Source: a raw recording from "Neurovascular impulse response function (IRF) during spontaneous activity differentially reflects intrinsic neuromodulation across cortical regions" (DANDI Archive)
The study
The authors image the dorsal cortex of awake, head-fixed mice at rest and ask whether the coupling between neuronal activity and haemodynamics depends on neuromodulation.

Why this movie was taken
It is one of many resting-state recordings, not chosen for what it shows, so it may be uneventful. Male Thy1-jRGECO1a mouse, no stimulus, windows over both hemispheres, anterior up (possibly rotated or mirrored). Left: population neuronal calcium (jRGECO1a). Middle: norepinephrine (GRAB-NE sensor). Right: total haemoglobin (blood volume, from reflectance). Each pixel shows change from its own clip median, brighter for more; black is outside the exposed cortex. The excerpt covers 54 s in 181 frames, about 0.3 s apart; in the middle and right panels alternate frames are interpolated. Single cells are not resolved, and the maps are smoothed. Fluorescence was corrected for haemoglobin absorption, but vessel artefacts can remain; motion and bleaching were not further corrected. No spatial scale. Logged behaviour: pupil about 33-44% of eye diameter, largest at 8-10 s and smallest near the end; whisking mostly raised from 4 to 32 s; body movement highest at 30-32 s.

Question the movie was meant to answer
How do calcium, norepinephrine and blood volume vary across the cortex and over time during spontaneous activity, and how do they relate to each other and to arousal?

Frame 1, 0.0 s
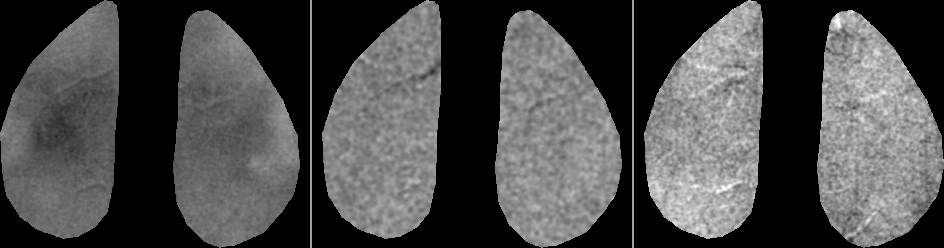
In the awake mouse cortex, excitatory neurons, ascending noradrenergic axons and blood vessels act on one another. jRGECO1a, driven by Thy1, reports pooled calcium in pyramidal neurons and their processes, largely superficial ones in widefield imaging. GRAB-NE reports extracellular norepinephrine, supplied by locus coeruleus axons that branch across the whole cortex. Total haemoglobin tracks blood volume. In other work, local activity dilates arterioles and raises blood volume about a second or so later, whereas norepinephrine released with arousal can constrict vessels as well as alter neuronal excitability. The experiment asks whether that neuromodulatory state changes how faithfully blood volume follows calcium.

At this moment neuronal activity is regionally uneven: calcium is lowest in a mid-lateral patch, probably somatosensory cortex, and higher along the lateral edge. A weaker counterpart in the other hemisphere fits bilaterally coupled networks. Norepinephrine is nearly uniform and seems close to its clip median, so there is no sign of a release surge. Blood volume appears above its median over much of the cortex, although calcium is not broadly raised; it may be left over from activity before the clip, but one frame cannot show that. The thin branching lines follow surface vessels, and in the calcium and norepinephrine maps they may be residual absorption or motion artefacts.

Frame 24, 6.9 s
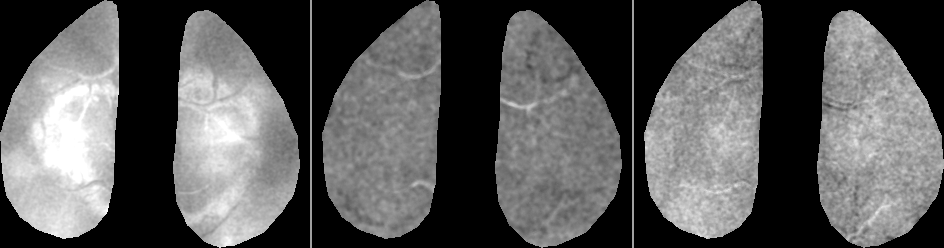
Cortical pyramidal neurons switch from small, shifting fluctuations to a strong bilateral burst. Calcium brightens briefly in matching lateral patches at 3.3-3.6 s and sinks again by 4.5 s. It then rises modestly across central cortex before surging within about 0.3 s at 6.9 s, strongest through the mid-cortex of one hemisphere and largely sparing frontal cortex. Whisking rose from about 4 s, body movement rises in the 6-8 s bin and the pupil is nearing its maximum, so this is probably sensorimotor recruitment during arousal. The asymmetry could reflect one-sided movement or posture, which the log cannot settle.

Norepinephrine sinks cortex-wide to a trough at about 5.4 s, then climbs by about 1.3% to its clip median by 6.6 s, before the calcium surge and while blood volume hardly changes. That order would allow locus coeruleus recruitment ahead of the burst, but the signal only regains its earlier level, so it is not a clear surge. Blood volume shows no matching local rise beyond perhaps faint central brightening, as expected if dilation lags. Its broad, second-scale swings weaken my earlier idea of leftover dilation at 0 s. Vessel lines repeatedly reverse contrast, favouring brain motion, so the small norepinephrine changes need caution.

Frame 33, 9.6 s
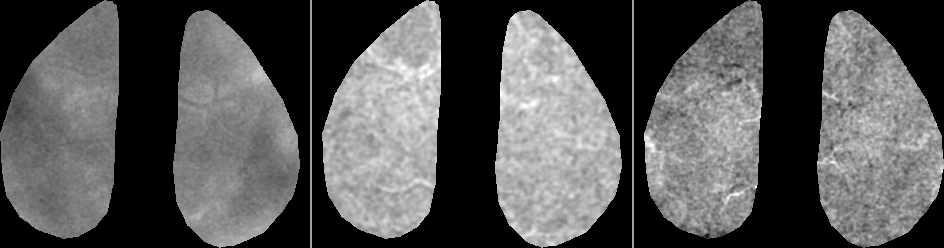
The calcium burst ends and the slower vascular and noradrenergic responses follow. Pyramidal calcium stays at its peak from 6.9 to 7.2 s and falls sharply by 8.1 s. A weaker arc of activity returns at 8.4-9.0 s, clearest in the same hemisphere but present in both, then subsides to about its pre-burst level by 9.6 s, probably as excitatory drive ends and inhibition takes over.

Blood volume brightens by 7.8 s, mainly in the mid-cortex of the more active hemisphere and along fine vessel branches, and has partly faded by 9.6 s. The place and roughly one-second lag fit neurovascular dilation, although motion sharpens the vessel edges.

Norepinephrine steps up across the whole cortex by about 1.6% at 8.4 s, most in frontal and mid-cortex, and stays raised through 9.6 s. It rises alike over mid-cortex, where blood volume is high, and frontal cortex, where it is low, so residual absorption cannot be the main cause. Broad locus coeruleus release fits, with the pupil at its maximum and movement raised. Frontal blood volume drops between 6.6 and 8.4 s, in step with the climbing norepinephrine and where calcium is weakest; constriction unopposed by local dilation is plausible, though a pressure change is not excluded.

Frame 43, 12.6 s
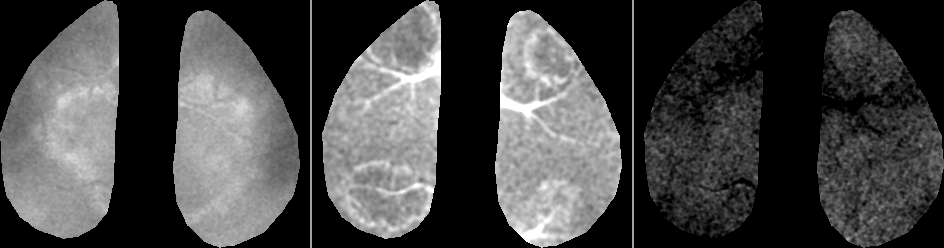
Pyramidal neurons now fire in repeated, brief, bilateral bursts rather than one sustained event. Calcium forms a mid-cortical arc at 10.5 s, falls by 11.1 s, stays low through 12.3 s and returns in nearly the same arc by 12.6 s. The recurring shape suggests the same sensorimotor network is re-engaged, probably with whisking and movement, which remain raised.

Blood volume carries a small local signal on a large cortex-wide one. It is already low everywhere at 10.2 s, before calcium rises. By 11.4 s it has recovered most in the mid-cortex that fired at 10.5 s and less in frontal and posterior cortex, a place and delay that fit dilation. It then drops across both hemispheres between 11.4 and 12.6 s. Noradrenergic constriction is possible, but so abrupt and widespread a fall favours a pressure, motion or optical change.

Norepinephrine between vessels stays raised throughout, with a modest dip around 11.4 s. It holds above its median while haemoglobin swings both up and down, so this plateau, now lasting about four seconds, is probably real release. At 12.6 s its brightest lines match vessels that darken in the haemoglobin map, so residual absorption probably inflates those lines.

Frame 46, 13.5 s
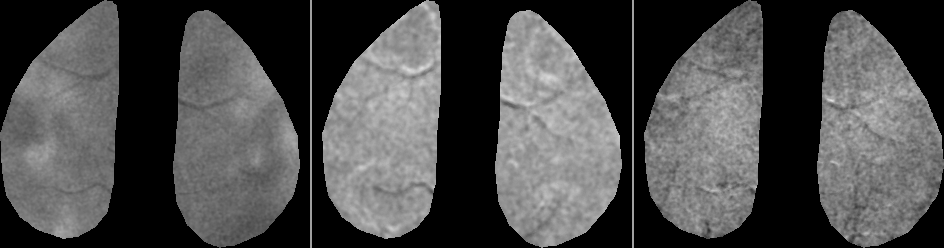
Pyramidal neurons complete another brief bilateral burst, and its focus shifts as it runs. Calcium concentrates at the anterolateral end of the arc in both hemispheres at 12.9 s, fills mid-cortex by 13.2 s, then collapses by 13.5 s, leaving small mid-lateral patches. Lateral cortex stays low during the burst, so activity is regionally selective; local inhibition or weaker input could explain this. The mirrored sequence suggests coupled sensorimotor networks, probably linked to ongoing whisking.

Blood volume recovers across both hemispheres by 13.2 s, somewhat more in medial mid-cortex by 13.5 s. This burst may add to the medial rise, but the recovery is too early and widespread to be mainly its dilation. Rebound from the 12.6 s drop, by pressure, motion or optics, is more likely.

Norepinephrine shows no clear release: tissue between vessels barely changes, while bright vessel lines fade or darken as haemoglobin recovers. That strengthens the artefact explanation for those lines at 12.6 s.

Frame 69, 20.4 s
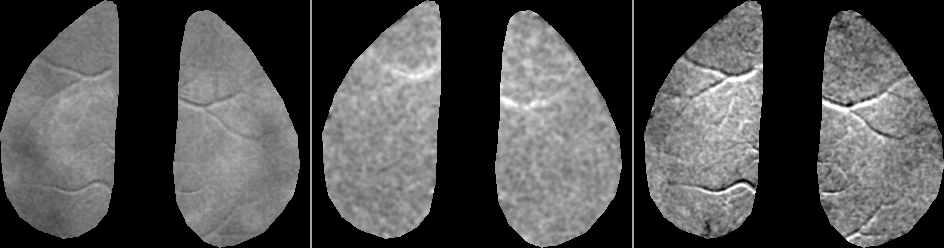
Pyramidal neurons pass through a quiet phase, then fire a rising series of bilateral bursts. Calcium shows only small, shifting patches from 13.8 s and is low across much of one hemisphere at 16.8 s. A first mid-cortical burst comes at 17.4 s, with a compact lateral hot spot in one hemisphere and small paired medial spots in both. Another follows at 18.6 s, and by 19.2 s activity surges at least as strongly as at 7 s, sparing lateral and frontal cortex more, before collapsing by 20.1 s. Whisking and movement are raised again, so sensorimotor recruitment is likely.

Norepinephrine leaves its plateau after 13.2 s. Its dip at 14.4 s lasts a single sample and is followed by a rebound at 15.0 s, so it says little alone; the slower decline to 17.4 s is more believable, and it climbs again modestly by 20.4 s as movement resumes.

Blood volume jumps everywhere within one sample at 16.2 s, without matching calcium or norepinephrine, so a pressure, motion or optical change is likelier than relaxed constriction. It sinks as the 19.2 s burst begins, then by 19.8 s rises most in both mid-cortices while frontal cortex stays lower. That place and delay of under a second fit neurovascular dilation.

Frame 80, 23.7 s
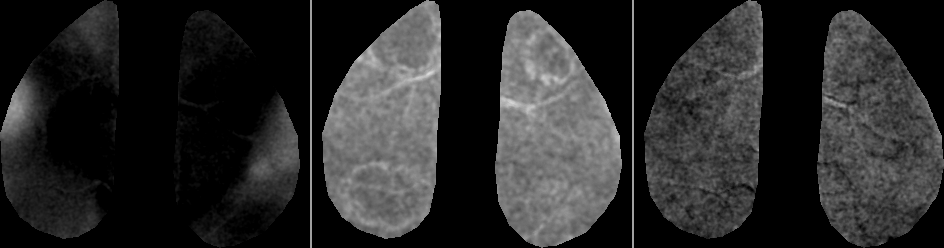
Pyramidal neurons fire two more pulses, ending in the most focal burst so far. The mid-cortical calcium arc re-forms in both hemispheres at 20.7 s, dips at 21.3 s and returns by 21.6-22.2 s, when two hot spots stand out at its anterior and lateral ends in one hemisphere and activity spreads toward frontal cortex. The other hemisphere responds more weakly. The lateral spot sits where it did at 17.4 s. The burst fades by 23.1 s, leaving small anterior and lateral patches. The hot spots may be separate body-part fields of one sensorimotor network, driven by whisking or a one-sided movement.

Blood volume is modestly higher in the same mid-cortex than in frontal or lateral cortex at 22.2-22.8 s, about a second after the burst, as expected for dilation. The norepinephrine signal jumps everywhere at 21.0 s but is gone by 21.6 s. The GRAB-NE1m version of the sensor unbinds slowly (PMC11537968), so a one-sample spike is probably optical.

Blood volume falls everywhere from 23.4 s, before calcium plunges off scale in medial cortex for one sample at 23.7 s; that plunge is too brief and cortex-wide to read as silencing, and an optical fault is likelier. The norepinephrine rings keep the same positions as at 10.8 and 12.6 s and recur in another recording of this mouse, so they mark fixed sites, probably of unusual sensor expression.

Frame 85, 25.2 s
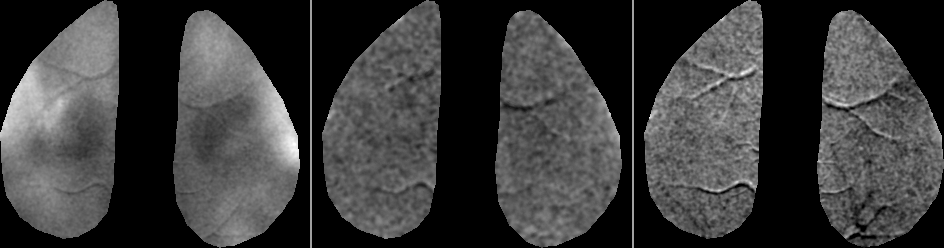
Pyramidal activity shifts from central to lateral cortex in both hemispheres. Calcium is broadly raised at 24.0 s, contracts to medial mid-cortex by 24.3 s, more in one hemisphere, then fades. By 24.9 s that region is low and the lateral margins begin to brighten, strongly by 25.2 s. Probably one sensory network disengages as another, perhaps auditory or lateral somatosensory, is recruited; inhibition could deepen the medial low. Motion may exaggerate the edge signal, since vessel lines sharpen together at 25.2 s.

The same lateral-high, medial-low layout at 23.7 s suggests that the earlier pattern was partly neural, although its extreme, one-sample blackout still looks faulty.

Norepinephrine gives no believable release: tissue between vessels stays near its median while the rings are bright, then sinks by 25.2 s. The rings fade gradually from 24.0 s as haemoglobin recovers, so here they probably reflect uneven absorption correction at those fixed sites rather than transmitter. Blood volume was at its low at 24.0 s and recovers about two-thirds of the way in both hemispheres by 24.6 s, least in posterior cortex, too broadly to be dilation following the medial activity; recovery from a pressure, motion or optical disturbance is likelier.

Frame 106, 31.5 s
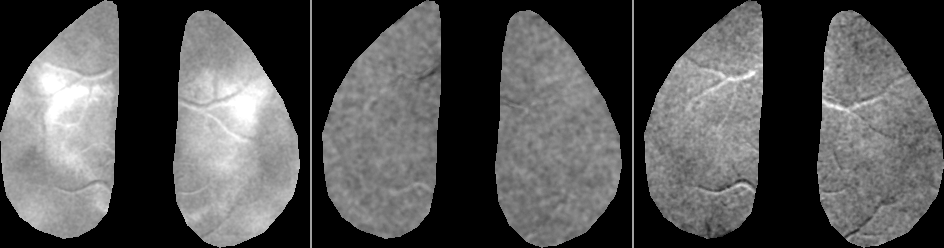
Pyramidal neurons pass through alternating weak states, then fire a strong bilateral burst as the mouse moves. The lateral activity reverses by 25.8-26.1 s: medial patches are active, more in one hemisphere, while lateral cortex is low on both sides. The low then extends across mid-cortex at 26.4 s, and calcium is nearly even by 27.3 s. A mid-lateral patch, probably whisker somatosensory cortex, activates by 28.2 s with a weaker opposite counterpart and shrinks by 29.4 s. The mid-cortical arc begins in both hemispheres at 30.0 s, strengthens first in one at 30.6 s and is strong in both by 30.9-31.5 s, reaching anterolateral cortex. Logged body movement peaks here, so limb-related sensorimotor cortex is probably recruited, although motion sharpens the vessel lines.

Blood volume is broadly raised at 27.0 s while calcium is low. It drops everywhere at 28.2 s and recovers by 29.4 s, too uniformly to follow the patch. At 31.2-31.5 s it is slightly higher in anterolateral and mid-cortex than in posterior cortex, which may begin dilation.

Norepinephrine rises everywhere for one sample at 28.8 s, too brief to trust. It is slightly higher at 31.5 s than at 30.6 s, but similar to 26.4 s, so movement-linked release remains unproven.

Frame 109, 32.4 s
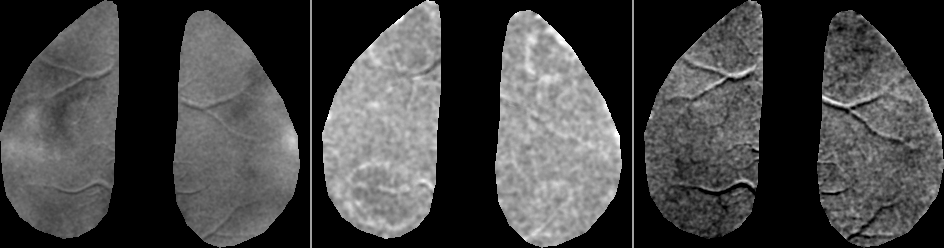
Pyramidal neurons end the movement-associated burst, and the network that fired most strongly falls below baseline. Calcium weakens along the arc by 31.8 s, is much more even by 32.1 s and leaves a dark imprint of the anterior arc by 32.4 s, more weakly in the other hemisphere. That shape favours a true neural low, perhaps from inhibition or loss of drive. Mid-lateral patches brighten in both hemispheres, probably as another sensory field is recruited.

Blood volume at 31.8 s is higher in anterolateral and medial mid-cortex of both hemispheres than in lateral or posterior cortex, matching the burst about half a second to a second earlier and fitting dilation. It darkens widely by 32.4 s, faster than constriction would probably achieve.

Norepinephrine rises everywhere from 31.2 s to 32.4 s. The first half of that rise, about 0.8% by 31.8 s, comes while haemoglobin is unchanged, so absorption cannot explain it, and release following the movement peak is likely. The haemoglobin drop may inflate the 32.4 s level. The rings brighten in their usual fixed places and grade with the tissue signal, so they argue for uneven sensor response at those sites rather than brain displacement.

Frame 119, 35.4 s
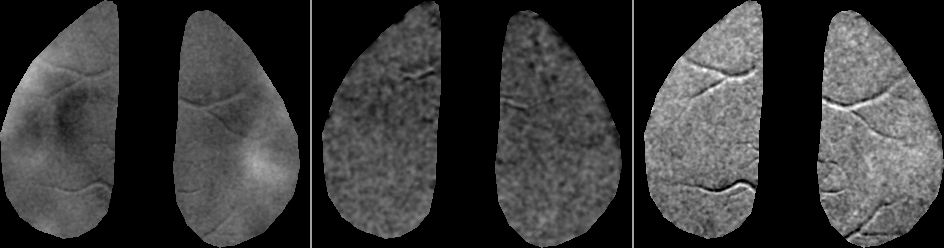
Pyramidal neurons stay in a quieter, patchy state after the movement, while norepinephrine falls and blood volume recovers across both hemispheres. Calcium forms weak, changing patches, relatively higher in frontal and anterolateral than posterior cortex at 32.7-33.3 s. It brightens along lateral cortex by 34.5 s and concentrates in a mid-lateral patch of one hemisphere by 35.4 s, probably a sensory field. The dark mid-cortical arc is gone by 33.3 s but returns by 35.4 s in the hemisphere opposite that patch, the same one that darkened at 32.4 s, without a strong preceding burst. It is therefore not simply post-burst suppression.

Norepinephrine stays high to 33.6 s, then drops by about 1.2% to 34.2 s and is low by 35.4 s. The raised level has lasted about two seconds, and the drop comes while haemoglobin hardly changes, so absorption cannot account for it. Release after movement followed by clearance is the likeliest reading, although the fall is quick for clearance alone.

Blood volume rises first in frontal cortex and last in posterior cortex. That gradient matches the earlier calcium gradient, so local coupling probably contributes; relief of noradrenergic constriction could add to the overall recovery.

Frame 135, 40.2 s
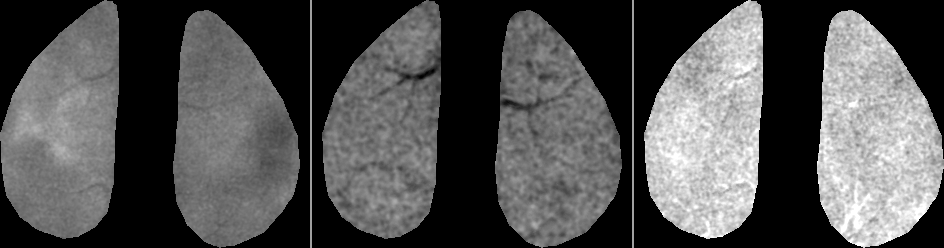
Pyramidal activity alternates between mid-cortical lows and lateral patches while blood volume climbs to a peak equalled only at 16.2 s, in a calmer mouse whose logged whisking burst has ended. At 35.7 s medial and mid-cortical calcium falls deeply in both hemispheres, then recovers by 36.9 s. Lateral patches brighten on both sides at 37.2-37.5 s and flank anterolateral lows at 37.8 s. At 38.7 s one hemisphere's mid-lateral patch, probably a sensory field, flares; central cortex then brightens in both hemispheres at 39.9 s, leaving a modest arc in only one by 40.2 s.

Blood volume is lowest in mid-cortex and spared laterally at 38.4 s, then rises first in lateral cortex by 39.0 s. Both follow the calcium pattern by about a second, as local coupling would predict. The jump to 40.2 s covers both hemispheres and far exceeds the calcium's reach; a systemic pressure change or motion could cause it.

Norepinephrine is low apart from a one-sample rise at 36.0 s. From 38.4 to 40.2 s it drifts up as blood volume rises, so relaxing noradrenergic constriction does not explain the peak, and neither does absorption explain the sensor's rise.

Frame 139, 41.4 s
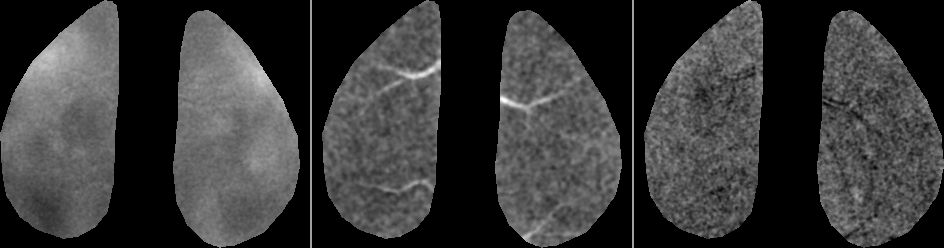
Pyramidal activity leaves mid-cortex and moves to anterolateral cortex, first in one hemisphere and then in both. The one-sided calcium arc is gone by 40.5 s, when the anterolateral margin flares on that side and a small anterior mid-cortical spot lights up opposite. Both weaken by 41.1 s, then both anterolateral margins brighten at 41.4 s while the first hemisphere's medial mid-cortex and posterolateral cortex are low. This is probably an orofacial sensorimotor field recruited through bilateral coupling.

Blood volume falls steadily across both hemispheres from its peak to a low within 1.2 s, including over the newly active margins, where any dilation may still be delayed. Norepinephrine between vessels dips at 40.8 s together with blood volume and only partly recovers, so no release surge precedes the fall; a systemic pressure swing or brain motion fits better than constriction. The sensor's bright vessel lines oppose darkened haemoglobin lines, so they are probably artefacts.

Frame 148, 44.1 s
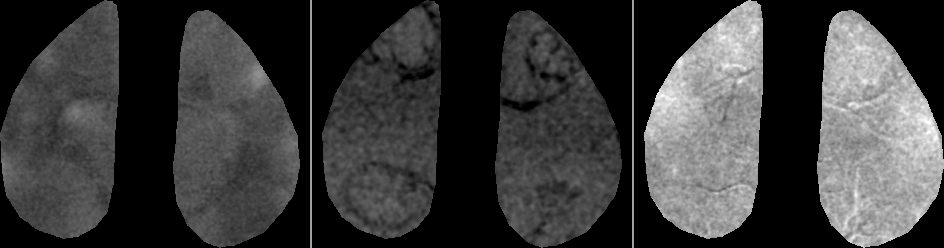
Pyramidal neurons re-engage the anterolateral fields, and activity then shifts to medial cortex in both hemispheres. Calcium drops by 42.0 s, leaving a dark mid-cortical patch in one hemisphere by 42.3-42.6 s. At 42.9 s lateral and anterolateral patches flare on both sides while medial cortex falls deeply in both hemispheres; frontal cortex joins the flare at 43.2 s. By 43.8 s the pattern has inverted, with medial mid-cortex active and lateral cortex low, and this largely collapses by 44.1 s. Probably coupled orofacial and medial sensorimotor networks alternate, each low deepened by inhibition.

Blood volume partly recovers by 42.0 s, then rises by 43.8 s most along both lateral margins and in frontal cortex, while mid-cortex lags. That pattern matches the calcium flare at 42.9-43.2 s about 0.6-0.9 s earlier, as dilation would; the regional excess begins by 43.2 s, so the 41.4 s activity probably contributes. The global part may be systemic.

Norepinephrine rises by 42.0 s and holds to 43.2 s, then falls with the haemoglobin rise, so it does not clearly lead. Added absorption may deepen the fall, but the fall lacks haemoglobin's lateral emphasis. The fixed rings turn dark in the same places as before, as expected when the sensor signal is low at unusually responsive sites.

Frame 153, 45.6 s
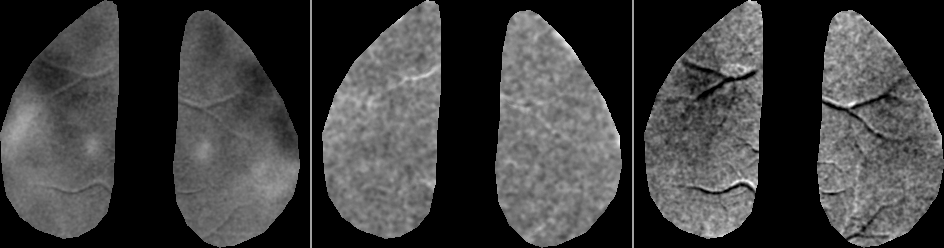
Pyramidal neurons move from an uneven, lateralised low into a more symmetric pattern. Calcium falls anterolaterally in one hemisphere at 44.4 s, and the low extends through its mid-lateral cortex by 44.7 s; the opposite lateral margin flares briefly at 45.0 s. By 45.6 s the suppressed mid-lateral field has rebounded, posterolateral cortex opposite is active and small medial spots light up in both hemispheres, while both anterolateral regions are low. The spots also appear faintly at 44.4 s and sit where paired spots appeared at 17.4 s, so they probably mark one callosally coupled field, perhaps hindlimb or parietal cortex.

Blood volume falls everywhere from 44.4 to 45.0 s, most in the anterolateral and lateral cortex of the hemisphere with the deeper calcium low. Reduced dilatory drive after the lateral low at 43.8 s may contribute, though the global fall needs another cause.

Norepinephrine stays low while blood volume falls, so neither release nor absorption accounts for that fall. It jumps by about 1.5% everywhere only between 45.0 and 45.6 s, when haemoglobin is steady. A single late sample cannot establish release, and it comes too late to have constricted the vessels.

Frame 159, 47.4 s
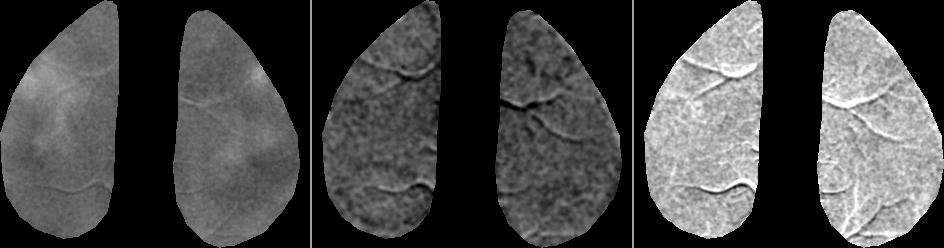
Blood volume keeps a local imprint of earlier low activity, then rises everywhere. It is lowest in anterolateral and mid-cortex, more clearly in one hemisphere, where calcium was low from 44.4 to about 46.2 s. This low persists into 46.8 s after calcium begins recovering, fitting delayed loss of dilatory drive. Blood volume then climbs across both hemispheres at 47.1-47.4 s, too broadly for the weak calcium to explain; a systemic pressure swing or motion, suggested by reversing large-vessel contrast, could cause this.

Norepinephrine falls between 45.6 and 46.2 s while haemoglobin barely changes, but it only returns to its level at 45.0 s, so the 45.6 s rise lasted a single sample. A sensor that unbinds slowly should not follow transmitter that fast, and a mutant sensor blind to norepinephrine shows sample-to-sample scatter of similar size. The order therefore gives no good evidence that constriction relaxed before blood volume rose. Norepinephrine simply stays low.

Pyramidal activity leaves the paired medial spots by 46.2 s, reaches lateral cortex in both hemispheres at 46.5 s, then spreads weakly through central cortex. By 47.4 s both anterolateral fields are active again.

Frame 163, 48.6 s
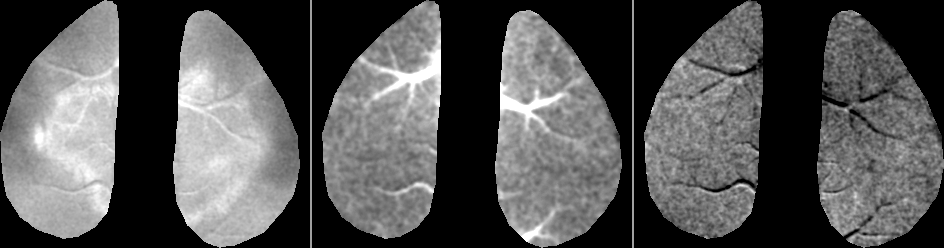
Pyramidal neurons pass from small, shifting foci into an abrupt bilateral burst. Calcium flares in both anterolateral fields at 47.7 s, moves to mid-cortex of one hemisphere at 48.0 s and condenses there into a mid-lateral spot at 48.3 s. By 48.6 s mid-cortex is active in both hemispheres, largely sparing lateral cortex and weaker frontally, with the spot still bright at the active zone's edge. The spot lies close to the lateral hot spot of 17.4 and 21.6 s. It may be a sensory column that joined, or helped trigger, the wider network. Logged whisking is raised again from 46 s and body movement from 48 s, after about 14 quiet seconds, so this burst fits the same movement-linked sensorimotor recruitment as the earlier ones.

Blood volume falls in both hemispheres from 47.4 s, before the burst, so the burst cannot have started the fall, and any dilation it evokes is still to come. Norepinephrine between vessels rises by about 1.4% over the same interval, so release with constriction is possible as the mouse becomes active. The two signals move as mirror images here, however, and the sensor's brightest lines match darkening vessels, so residual absorption probably contributes.

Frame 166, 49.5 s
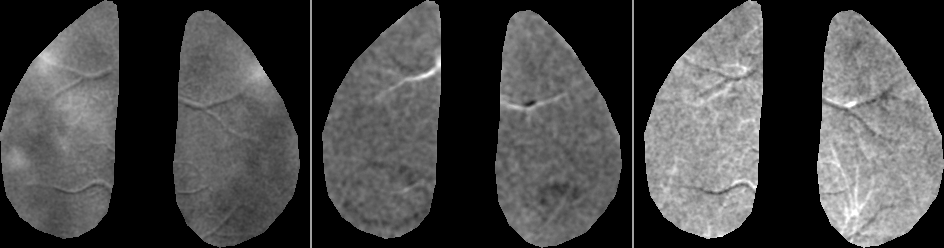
Pyramidal neurons end the bilateral burst and activity passes back to the anterolateral fields. Calcium fades first in one hemisphere by 48.9 s, while its posterolateral cortex flares briefly; the opposite arc persists to 49.2 s, its hot spot now further anterior. By 49.5 s both anterolateral margins are active, a small lateral patch remains in the longer-active hemisphere, and the other is low across mid- and posterior cortex. The hemispheres are therefore coupled in recruitment but not in decay, probably through local differences in drive and inhibition.

Blood volume rises everywhere by 49.2 s, including frontal cortex where the burst was weak, so dilation after the burst cannot explain it all. It is highest in the posterior cortex of the hemisphere whose posterolateral field flared, where fine branches brighten, so local dilation there is plausible.

Norepinephrine slips only slightly as haemoglobin rises to 49.2 s and is falling further by 49.5 s, although haemoglobin has stopped rising. Absorption therefore does not explain the decline, and the 48.6 s elevation may include brief release with the burst. Its bright vessel lines shrink as haemoglobin recovers and remain suspect.

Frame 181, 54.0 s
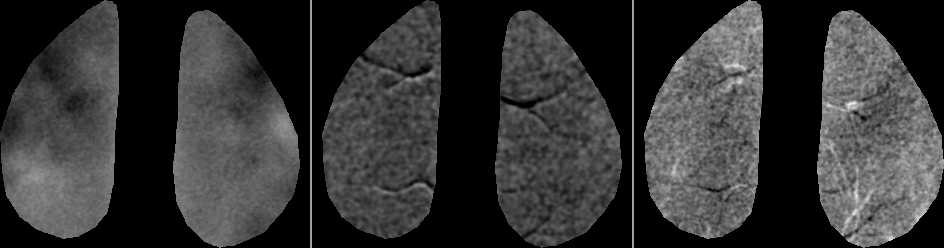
Pyramidal neurons fire one more mid-cortical burst, then settle into a lateralised, low state. Calcium is strong by 50.1 s and shows two hot spots in one hemisphere at 50.4 s, with a weaker opposite response. It broadens laterally there by 51.0 s, then that hemisphere's anterior mid-cortex goes dark by 51.6 s as the opposite lateral cortex flares. Paired hot spots resembling those at 21.6 s suggest the same circuit is re-engaged; whisking and body movement are raised in this bin too, so a movement-linked origin is favoured. Both behaviours drop after 52 s as calcium sinks, and paired anterolateral lows at 52.5 and 54.0 s probably reflect inhibition or withdrawn drive.

Blood volume jumps everywhere between 50.4 and 51.0 s, too fast and uniformly for burst-evoked dilation alone, although it rises somewhat more in the active mid-cortex than frontally. By 54.0 s it is lowest across mid-cortex, spared laterally, possibly because local drive has waned.

Norepinephrine shows little mirroring of haemoglobin here. Apart from a one-sample rise at 52.2 s it stays low, also as blood volume falls from 53.4 to 54.0 s, so a fresh noradrenergic surge does not explain that final vascular fall. Low release fits the small pupil, but uncorrected bleaching could also lower the late signal.

